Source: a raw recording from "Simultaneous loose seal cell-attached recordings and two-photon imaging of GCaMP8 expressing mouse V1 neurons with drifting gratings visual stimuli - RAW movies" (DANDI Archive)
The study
Layer 2/3 neurons of mouse primary visual cortex express a jGCaMP8 calcium sensor from an AAV (synapsin promoter). In lightly anaesthetized mice, the authors image cell bodies and neuropil while a loose-seal pipette records one neuron's action potentials, to test how quickly and reliably fluorescence reports them.

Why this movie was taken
It is one of many such recordings, not chosen for what it shows, and may be uneventful. Mouse 478407, jGCaMP8f (brighter as calcium rises), about 136 µm deep. Top panel: fluorescence. Bottom: dF/F in the same field, against each pixel's 25th percentile in this clip, -10.7% (black) to +80.2% (white). The recorded putative pyramidal neuron is about 50% from the left and 61% from the top of each panel. Pixels 0.42 µm. Clip 0-32.79 s, 201 frames, each averaging 20 raw frames taken at 122 Hz (about 0.16 s), so faster changes are blurred. Lightly smoothed; motion and bleaching uncorrected. Full-field gratings (1 Hz): 225° 1.8-3.8 s, 90° 5.8-7.8, 225° 9.8-11.8, 90° 13.8-15.8, 360° 17.8-19.8, 270° 21.8-23.8, 270° 25.8-27.8, 180° 29.8-31.8 s.

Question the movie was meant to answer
Does fluorescence of the recorded neuron, other cells or neuropil change during the clip, where, and with what timing relative to the gratings?

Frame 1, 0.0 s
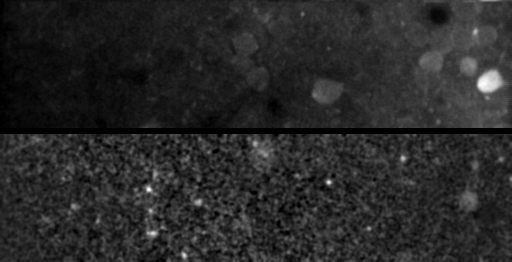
Layer 2/3 of visual cortex is a mesh of axons, dendrites and synapses (neuropil) around pyramidal cell and interneuron bodies. When a neuron fires, voltage-gated channels admit calcium, which jGCaMP8f binds and brightens within milliseconds; buffering and extrusion then dim it over roughly a hundred or more. Synaptic input or backpropagating spikes can also raise calcium in single dendrites, spines or boutons. Drifting gratings of different directions, the first at 1.8 s, will test which of these elements respond.

Before any stimulus, most cells appear quiet. The recorded neuron, the lower of two dim neighbouring somata near the centre, is barely brighter than the neuropil and shows no dF/F elevation, as expected of a cell at low resting calcium. The brightest soma, near the right edge, is also flat in dF/F, so its brightness is steady, probably from strong expression or high resting calcium. A small round soma beside it and a patch near the top of the field above the recorded cell are modestly raised, suggesting spontaneous activity, though one frame cannot exclude drift or bleaching. Small hot spots, some in a row in the dim left neuropil, are probably active varicosities or dendritic segments; low baseline there exaggerates noise. Dark round gaps are probably vessels or unlabelled cells.

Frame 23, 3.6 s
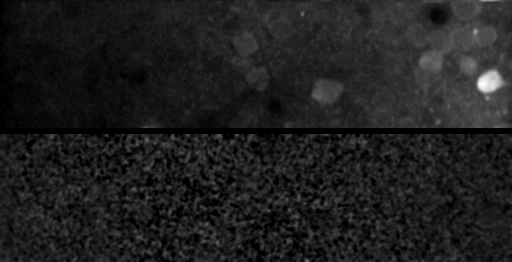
Part of the local network fires in brief, recurring bursts that begin without a stimulus, then falls quiet while the first grating (225°) is still on. The brightest soma shows a short rim at 0.3 s. The small round soma beside it fades after 0 s and brightens again from 1.6 s, before the grating, peaking near 35% at 1.8-2.0 s and returning to near baseline by 3.6 s. Several of the same neuropil puncta and the patch above the recorded neuron return with it at 1.8 s, so bleaching cannot explain the earlier signals. Shared input, or anaesthesia-linked synchronous activity, probably recruits these elements together.

The strongest event is in a partly visible cell at the field's lower edge below the brightest soma, with an ascending process. It is raised by 1.1-1.3 s and already strong at 1.6 s, before the grating, so its peak at 2.0 s is not a visual response.

The left neuropil behaves differently: it starts to lift about 0.5 s after onset, peaks at about 7% near 2.6 s and is gone by 3.6 s, as expected if grating-driven synaptic input adapts. The recorded neuron shows no clear change.

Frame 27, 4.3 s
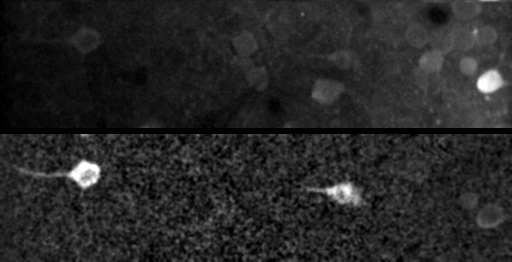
A volley of spiking spreads through separate cells just after the first grating ends at 3.8 s. The brightest soma rises first, at 3.9 s. By 4.1 s it is stronger and is joined by two round somata near the upper right vessel and by a cell between that group and the recorded neuron. By 4.3 s those round cells have quieted and the brightest soma is fading, while the intermediate cell climbs further and a previously near-invisible neuron at far left jumps to the top of the scale within one 0.16 s frame, probably from a burst of spikes.

Calcium also rises in a process leaving each of the last two cells, probably a dendrite invaded by backpropagating spikes. The dim centres fit nuclei, where sensor is scarce or calcium rises less.

The timing suggests an offset response or a spontaneous network event; one trial cannot separate them. The recorded neuron and the neuropil show no clear change, so recruitment is selective.

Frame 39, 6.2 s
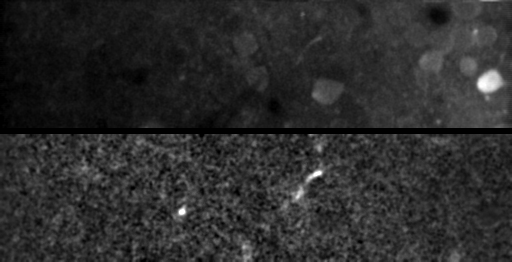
The volley ends cell by cell, and then, early in the 90° grating, calcium rises in isolated processes rather than somata. The intermediate cell is almost dark by 4.6 s, whereas the far-left neuron peaks at 4.4 s and decays until about 5.9 s, with a plateau at 5.3-5.7 s that probably reflects residual spiking. Its process dims before its soma, as expected of a thin process with high surface-to-volume ratio. Its centre overtakes the rim by 4.4 s and stays brighter as the cell dims, favouring delayed entry and slower clearance of nuclear calcium over scarce sensor as the cause of the earlier ring.

The brightest soma, fading at 4.3 s, rises again at 4.4 s, implying renewed spiking. The lower-edge cell fires at 4.8 s and again at 5.6-5.7 s, with its ascending process, so it is active before the grating begins at 5.8 s.

An oblique neurite up and right of the recorded neuron lights at 6.1 s, about 0.3 s into the grating, and strengthens at 6.2 s, when a spot far to its left joins and the neuropil lifts by about 7%. They are probably a dendrite or axon of an out-of-plane cell and a bouton or spine, possibly visually driven. The recorded neuron remains quiet.

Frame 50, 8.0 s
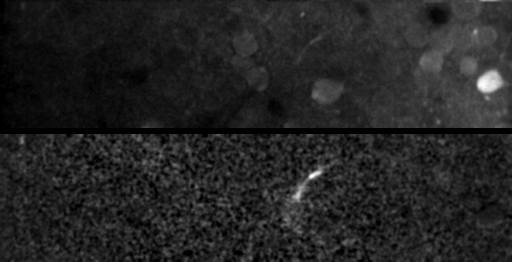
The 90° grating drives a sustained, weak rise in the neuropil, about 5-8% until just after offset, while individual elements give repeated brief transients. The oblique neurite is dim by 6.6 s, rises again at 6.9 s, sinks by 7.5 s, and turns up once more at 7.7 s to a strong peak at 7.9 s. Its three peaks, 0.4, 1.1 and 2.1 s after onset, probably reflect bursts in its parent cell, and their roughly 0.7-1 s spacing fits input paced by the 1 Hz grating. Because the last rise begins before the grating ends at 7.8 s, it is not purely an offset response.

The spot to the left returns at the same place at 7.2-7.4 s, while the neurite is weak, and is dark at 8.0 s, so it probably belongs to another cell. A second spot just beyond the neurite's lower end flashes at 7.5 s.

The brightest soma shows a short rim at 6.4 s. A round soma beneath the upper right vessel climbs during the grating to about 20% at 6.9 s and again at 7.7 s, and a far-left process and a lower right spot each light briefly. The recorded neuron shows no clear rise beyond the surrounding neuropil.

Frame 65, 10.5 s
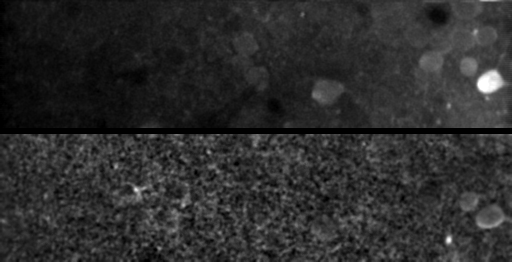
Spiking resumes in several cells between gratings, so these cells do not need a visual stimulus to fire. At 8.2 s, 0.4 s after the 90° grating ends and as the neurite goes dark, a nearly invisible soma left of the recorded neuron lights as a ring and fills in as it fades at 8.4 s. The brightest soma follows with a faint rim at 8.7 s, strengthening to about 30% at 9.2 s, when a few scattered processes join. The lower-edge cell then fires its largest burst so far, peaking at 9.5 s with its ascending process. By 9.7 s the brightest soma's signal has evened out, fitting calcium entering through the membrane, then reaching the nucleus late.

The far-left neuron fires a short burst centred on 9.8-10.0 s. It is already faintly raised before the second 225° grating begins at 9.8 s, so this is not a visual onset response.

The brightest rim rises again at 10.3 s, and the small round soma beside it joins at 10.5 s, as a compact spot above the lower-edge cell flashes separately, probably a bouton or spine. Left neuropil rises around a small branched hot spot, about 0.5-0.7 s after onset as in the first 225° trial, which supports visual drive. The recorded neuron shows no clear change.

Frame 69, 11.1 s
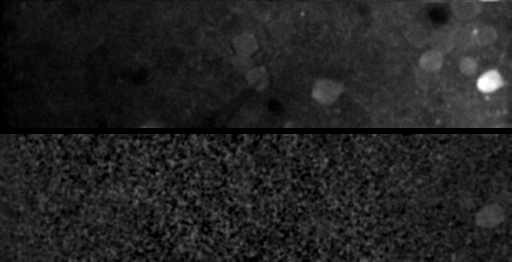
The second 225° grating is still on, yet calcium is falling across the field, so the activity seen at 10.5 s was a brief episode rather than a response held for the whole stimulus. The left neuropil and its branched hot spot weaken over 10.7-11.0 s and are gone by 11.1 s. The first 225° trial also rose and faded before the grating ended, which fits a transient or adapting visual input, though a spontaneous network fluctuation could do the same.

The brightest soma's rim strengthens at 10.7 s, then its signal evens out at 10.8 s and decays with its centre lagging the rim, repeating the delayed nuclear filling. Its small round neighbour fades after 10.5 s and is back to its earlier level by 10.8 s, probably because it fired fewer spikes.

A compact spot below and left of the recorded neuron flares only at 10.8 s, probably a bouton, a spine or a neurite crossing the plane. The recorded neuron stands out slightly as the neuropil around it dims, but shows no dF/F rise of its own.

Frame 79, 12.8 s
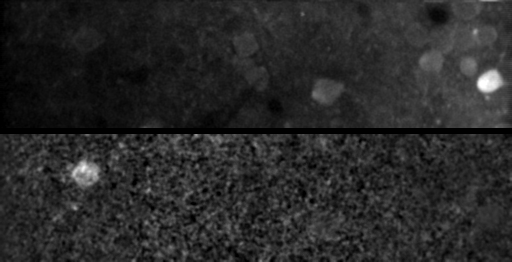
The far-left neuron fires again soon after a 225° grating ends, which fits an offset response. It is silent at 12.0 s, 0.2 s after offset, and strongly raised by 12.3 s, close to its delay of about 0.5 s after the first 225° trial. Offset firing can follow grating removal through disinhibition or rebound, and rebound depolarization has been reported in mouse visual cortex (PMC4537103). The cell's burst around 9.8 s, at a grating's start, shows that offset is not its only trigger.

Its soma dims slightly at 12.5 s, then is brighter and more evenly filled at 12.8 s. Because decay alone cannot raise the signal, it probably fired again while calcium was also reaching its nucleus.

The brightest soma, back near baseline by 12.0 s, lights at its rim at 12.3-12.5 s and is flat by 12.8 s, suggesting a smaller burst. A small patch at the upper edge flares alongside it, strongest at 12.6 s. The round cells near the upper right vessel, recruited last time, show no clear rise, so the volley is only partly repeated. The recorded neuron remains quiet.

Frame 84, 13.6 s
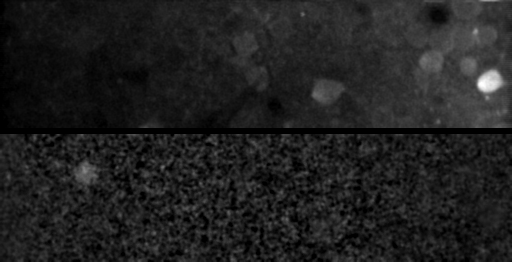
The far-left neuron keeps firing for about a second in the absence of a grating. Its soma climbs to its brightest, about 80%, at 13.0 s and stays high through 13.3 s. Without further spikes, a fast sensor like jGCaMP8f should already be dimming, so calcium was probably being topped up by repeated bursts. From 13.4 s it fades, as buffering and extrusion overtake entry. A beaded process reaching left from the soma lights at the 13.0 s peak, probably one of its own neurites.

A punctum below the soma lights at the same time, but it stayed dark during this cell's stronger burst at 4.4 s and flashes here together with puncta elsewhere that were also co-active at 0 and 1.8 s. It therefore probably belongs to that scattered set of boutons rather than to this neuron. Also at 13.0 s, a steep process descending from the upper edge, above and right of the recorded neuron, and a compact spot left of the brightest soma flash briefly; the brightest rim rises weakly at 13.1 s. The steep process is not the oblique neurite, which stays at baseline.

This shared activation, 1.2 s after offset, fits a spontaneous network burst at least as well as a prolonged off response. The recorded neuron shows no clear rise.

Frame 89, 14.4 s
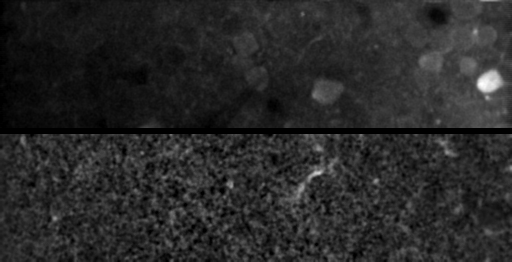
The 90° grating, which began at 13.8 s, again recruits the oblique neurite, the best evidence so far for visual drive. Its calcium is just detectable at 14.1 s and climbs along the segment through 14.3-14.4 s, close to its roughly 0.3-0.4 s delay in the first 90° trial. It stayed silent in the 225° grating between them and through the gap, so direction- or orientation-tuned input is a good explanation, though two trials do not prove it.

A compact spot beside the upper of the two central somata rises at 14.3-14.4 s. It lies closer to the recorded neuron than the spot that flashed in the first 90° trial, so it is a different bouton, spine or crossing neurite.

The far-left soma rebounds at 13.8 s, then fades to near baseline by 14.3 s. This burst coincides with onset, too early for a visual response, and favours ongoing spontaneous bursting over a pure off response.

A short process beside the upper right vessel brightens at 14.4 s, and the neuropil lifts by 3-4% from 14.1 s. The recorded neuron shows no clear rise.

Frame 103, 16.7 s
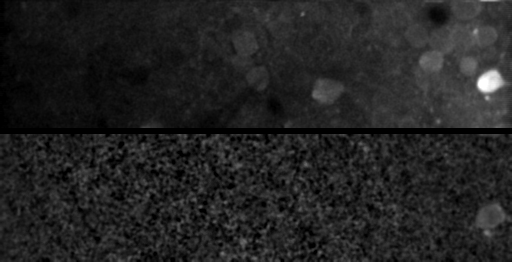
Through the rest of the 90° grating the neurite keeps pulsing, and two distant somata fire together only after it ends. The oblique neurite dips at 14.6 s, relights along its length at 14.9-15.1 s, more strongly than the first time, and is dim by 15.4 s. A weaker third rise at 15.9-16.1 s starts as a compact hot spot at its lower end. Peaks about 0.5, 1.3 and 2.1 s after onset nearly repeat the first 90° trial, which strengthens the case for input paced by the 1 Hz grating.

The spot beside the upper central soma peaks at 14.8 s, when a second spot flashes just below it, and returns at 15.9 s. The more distant spot that pulsed in the first 90° trial rises again only weakly, at 15.2 s. The neuropil stays a few percent up while the grating lasts.

At 16.2 s, 0.4 s after offset, the far-left neuron lights as a faint ring and the brightest soma as a rim; the far-left signal has gone by 16.6 s. The brightest rim strengthens at 16.6 s and fills inward by 16.7 s as a spot beneath it, probably its own process, lights. Far-left firing at about this delay followed both 225° gratings too, so it is not specific to 225° and now looks more like an offset response. The recorded neuron shows no clear rise.

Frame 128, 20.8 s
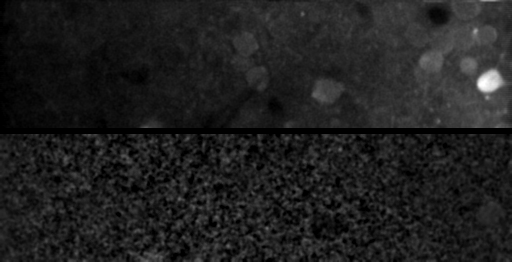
Around the 360° grating (17.8-19.8 s) several cells fire one after another, beginning before the stimulus, which points to spontaneous network activity. The brightest soma relights at 16.9 s. A partly visible cell at the lower edge, left of the recorded neuron, is active at 17.4 s with short segments beside it, probably its dendrite.

At 17.7 s the nearly invisible soma above that cell jumps to about 60% as a sharp ring, too early for visual drive. By 17.9 s its centre has risen to about 95% while the rim has not, a clear view of late nuclear filling, and only a trace remains by 18.7 s. An oblique process below the brightest soma, distinct from the lower-edge cell that fired earlier, lights at 17.9-18.0 s, and the brightest rim at 18.7 s. The neuropil and the oblique neurite show no clear response to this direction.

At 19.3 s the recorded neuron itself brightens by about 12% across its soma and decays over 0.3-0.6 s, without matching changes in its neighbours. The pipette detected no spike, so this could be a missed spike, subthreshold calcium or an out-of-plane process.

At 20.3 s, 0.5 s after offset, the far-left neuron fires again with the brightest rim, fading by 20.7 s. Its post-grating firing therefore follows several directions. By 20.8 s the field is quiet.

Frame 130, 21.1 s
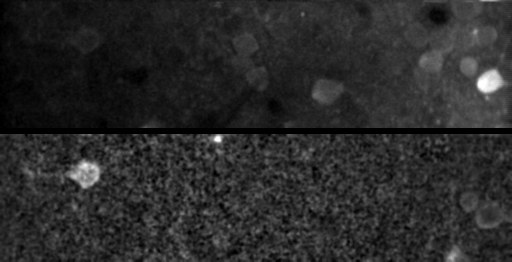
A synchronous burst recruits cells at opposite ends of the field during the gap between gratings, the clearest sign so far that shared network activity drives much of this spiking. The field is quiet at 21.0 s. Within one 0.16 s frame, calcium jumps in the far-left neuron and its leftward process, in the brightest soma and its small round neighbour, in the lower-edge cell and in a compact patch at the upper edge above and left of the recorded neuron.

The brightest soma shows a rim around a dark centre, as expected just after calcium entry, whereas the far-left soma is already partly filled.

This comes 1.3 s after the 360° grating ended and 0.7 s before the next. It is the far-left neuron's second burst in this gap, after the one at 20.3 s, so a pure offset response cannot account for it. An anaesthesia-related up state, perhaps one that the end of a grating makes more likely, is a plausible but unproven cause. The recorded neuron shows no clear rise, so recruitment remains selective.

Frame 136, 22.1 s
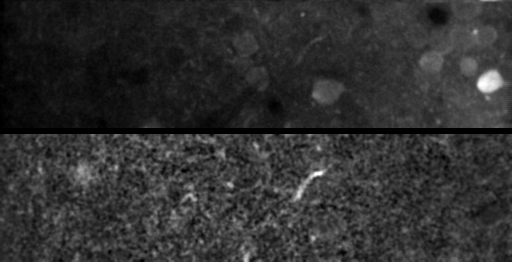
The network burst peaks and collapses before the grating, then a different set of processes responds at 270°. The far-left neuron's calcium climbs until 21.5 s, to about 130%, when its leftward process is lit. The brightest soma is already fading by then, so the far-left cell probably fired a longer train. Its process is dark by 21.6 s, while the soma dims steadily and by 22.1 s leaves a soft central glow without a rim, as expected if calcium clears last from the nucleus. The punctum beneath it flashes at 21.5 s along with puncta far away that have lit with it before, so it probably belongs to those boutons rather than to this cell. The lower-edge cell rises again at 21.5 s with its ascending process.

The 270° grating starts at 21.8 s. The oblique neurite is faint at 22.0 s and strong at 22.1 s, only 0.2-0.3 s after onset, as the neuropil lifts by about 11% across the left field and a hooked process brightens within it. Since 90° and 270° share an orientation, and this neurite was recruited in both 90° trials, orientation-tuned visual drive is now more likely. The recorded neuron shows no clear rise.

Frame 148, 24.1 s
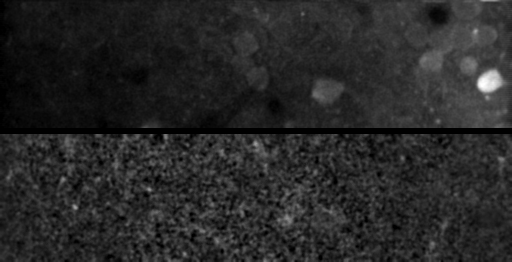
The 270° grating drives both repeated transients in the oblique neurite and the strongest neuropil response so far. The neuropil, already up about 11% at 22.1 s, peaks near 15% at 22.8 s and stays raised until the grating ends. The neurite is strong at 22.1 s, weak at 22.3-22.6 s, strong again at 22.9-23.1 s, dim at 23.4 s and strong once more at 23.8-23.9 s. These peaks, about 0.3, 1.3 and 2.0 s after onset, closely follow its timing in the 90° trials, as expected if its input is paced by the 1 Hz grating. A compact spot just beyond its lower end lights at 22.8 and most strongly at 23.8 s, and the distant left spot from the first 90° trial at 22.6 and 23.8 s.

Separately, scattered puncta brighten together across the field at 23.4 s, strengthen by 23.6-23.9 s and fade by 24.1 s, with the patch above the recorded neuron. Their shared timing fits boutons of one axon or a few co-active axons. A diffuse, soma-sized patch at the upper left rises at 22.6-23.1 s, perhaps from an out-of-focus cell.

After offset most activity collapses. The far-left and brightest somata stay quiet. The recorded neuron rises only a few percent with the surrounding neuropil, so neuropil light probably contributes.

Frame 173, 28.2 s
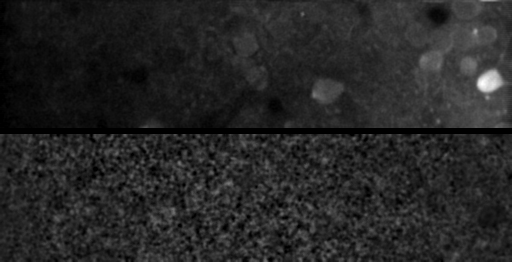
An ensemble from the start of the clip fires again between gratings, without a stimulus. A round soma beneath the upper right vessel rises by about a third at 24.6 s, 0.8 s after offset, and the small round soma beside the brightest cell joins, peaking at 24.8 s, with the patch above the recorded neuron. The same scattered puncta that lit at 23.8 s flash with them, as do weak signals in the far-left neuron at 24.6 s and the brightest rim at 24.9 s. The puncta dim within a few frames, whereas the two somata fade more slowly. The small round soma and the puncta rise together once more at 25.6 s, so those boutons may belong to this cell or share its drive.

The second 270° grating (25.8 s) then recruits different elements. The oblique neurite is weak at 26.2-26.4 s, strong along its length at 26.9-27.0 s, dim by 27.4 s and lit again at 27.9 s, just after offset. It has now pulsed three times, at similar delays, in all four 90° and 270° trials, which strengthens orientation-tuned, cycle-paced drive. The spot beside the upper central soma stays lit for much of the grating, and the more distant spot pulses at 26.7 and 27.7-27.9 s. The lower-edge cell fires at 27.9 s, and by 28.2 s the field is quiet. The recorded neuron shows no clear rise.

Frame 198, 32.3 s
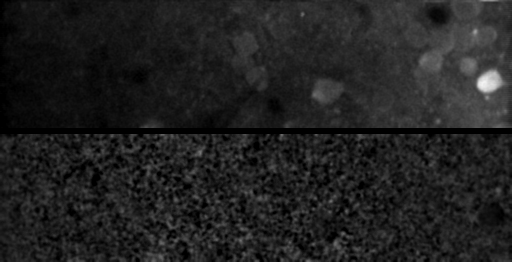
The 180° grating (29.8-31.8 s) raises neuropil calcium but leaves the oblique neurite at baseline. It was also not seen at 360°, the same orientation, so its preference for 90° and 270° holds, although 180° was shown only once.

Before onset, at 28.9-29.0 s, a patch at the upper edge, left of the recorded neuron, rises with nearby puncta and, at 29.0 s, a round soma beneath the upper right vessel brightens by about 17%. All have nearly gone by 29.5 s, fitting a small spontaneous volley.

At 30.2 s the left neuropil lifts, two spots flash within it, and the oblique process below the brightest soma lights, staying visible on and off until 31.6 s. It was also lit at 18.0 s in the 360° grating, but it appeared weakly at 270° too, so its tuning is open. The lower-edge cell beside it is silent. The neuropil peaks near 10% at 31.1 s, when a soma-sized patch left of the recorded neuron flares to about 40%, probably an out-of-focus cell, and both fade by 31.6-32 s.

The brightest soma falls about 4% below baseline, fitting silence with some bleaching or focus change. By 32.3 s the field is nearly quiet. The recorded neuron shows no clear rise here, in line with the absence of detected spikes.

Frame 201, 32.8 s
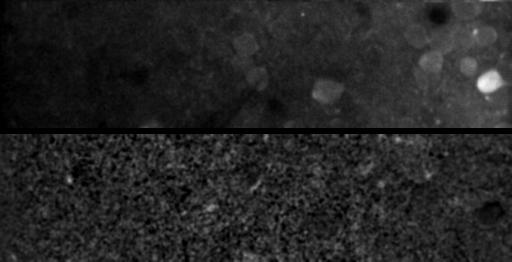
A new spontaneous event probably starts just as the clip ends. The network is near baseline from 32.3 to 32.6 s. Then at 32.8 s, 1.0 s after the 180° grating stops, calcium rises within one 0.16 s frame in a short oblique process just above the recorded neuron, a compact patch to that neuron's left, a punctum at far left, and several puncta around and below the upper right vessel. A pale round soma near that vessel may lift faintly too. Such a scattered, simultaneous rise fits boutons and dendrites sharing one volley of input; the field shows no sideways jump that would mimic it. A late offset response, or a small focus shift, is also possible, and with no later frame its decay cannot be checked.

The process lies to the left of the oblique neurite that responded at 90° and 270°, so it is probably a different one. The brightest soma stays slightly below baseline. The recorded neuron shows no clear rise, so it does not take part in this event.

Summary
When these layer 2/3 neurons fire, calcium entry brightens jGCaMP8f, and buffering and extrusion then dim it. Here two kinds of activity overlap. Somata fire in sparse, brief bursts, mostly between gratings: a volley crossed separate cells at 3.9-4.8 s, the far-left neuron fired again from 12.3 s to about 14 s, at 16.2 s and at 20.3 s, cells at opposite ends of the field brightened within one frame at 21.1 s, and another ensemble, with many puncta, recurred at 24.6-25.6 s. Shared drive under anaesthesia probably explains much of this; correlated spontaneous activity is known to increase under isoflurane in mouse V1 (PMC4338011). During gratings, in contrast, the neuropil lifts by 5-15% in most trials, and an oblique neurite pulses at 90° and 270°. The recorded neuron stayed near baseline except for one transient of about 12% at 19.3 s; its pipette detected no spikes.

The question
The movie answers in part. Neuropil: yes. It rises in seven of eight trials, usually 0.2-0.6 s after onset (later, about 1.1 s, for the second 90° and the 180° gratings' main rise), most strongly for the first 270° grating (about 15%), with no clear response at 360°. Reliable neuropil responses to gratings have been measured in mouse V1 (PMC5519560). The oblique neurite responds in all four 90° and 270° trials, first 0.2-0.4 s after onset, and not at 225°, 180° or 360°. Other cells: the far-left neuron never starts a burst once a grating is established. It fires 0.4-0.5 s after four of the eight gratings (both 225°, one 90° and the 360°), which suggests an offset or rebound response, but it also bursts at other times in the gaps. The recorded neuron shows no consistent response: it drifts up a few percent with the neuropil in some trials, and its 19.3 s transient, 1.5 s into the 360° grating, occurred once. Undetected spikes, subthreshold calcium or an out-of-plane process could cause it.

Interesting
1. The neurite probably carries orientation-tuned, cycle-paced activity: 90° and 270° share an orientation, and in each of the four trials it peaks about 0.4, 1.2 and 2.1 s after onset. Confidence is moderate to high for tuning and moderate for pacing, since the spacing is slightly under 1 s. Many randomised trials at several temporal frequencies, plus tracing it to its parent cell, would test both.

2. Calcium appears at the rim of somata and fills inward later: in the brightest soma (8.7-9.7, 10.3-10.8 and 16.2-16.7 s), the far-left soma, and most sharply in the soma that rings at 17.7 s, whose centre overtakes its rim within one frame. This fits calcium spreading into the nucleus, where it could influence transcription; in hippocampal neurons the nuclear envelope itself adds no measurable delay (PMC1950097), so diffusion distance, buffering or slower clearance may set the lag. Confidence is moderate; repeated spiking could contribute. Faster imaging with a nuclear marker and nucleus-targeted sensor would test it.

3. Distant cells and puncta co-activate in different combinations (4.1, 21.1 and 24.6 s), and several of these volleys follow a grating's end. One recurring set of puncta lights as a unit, often with the small round soma, so they may be boutons of one or a few axons. Confidence is high for the co-activation and low for its cause. Local field potential recording, long stimulus-free periods and varied grating durations would separate up states from offset responses.

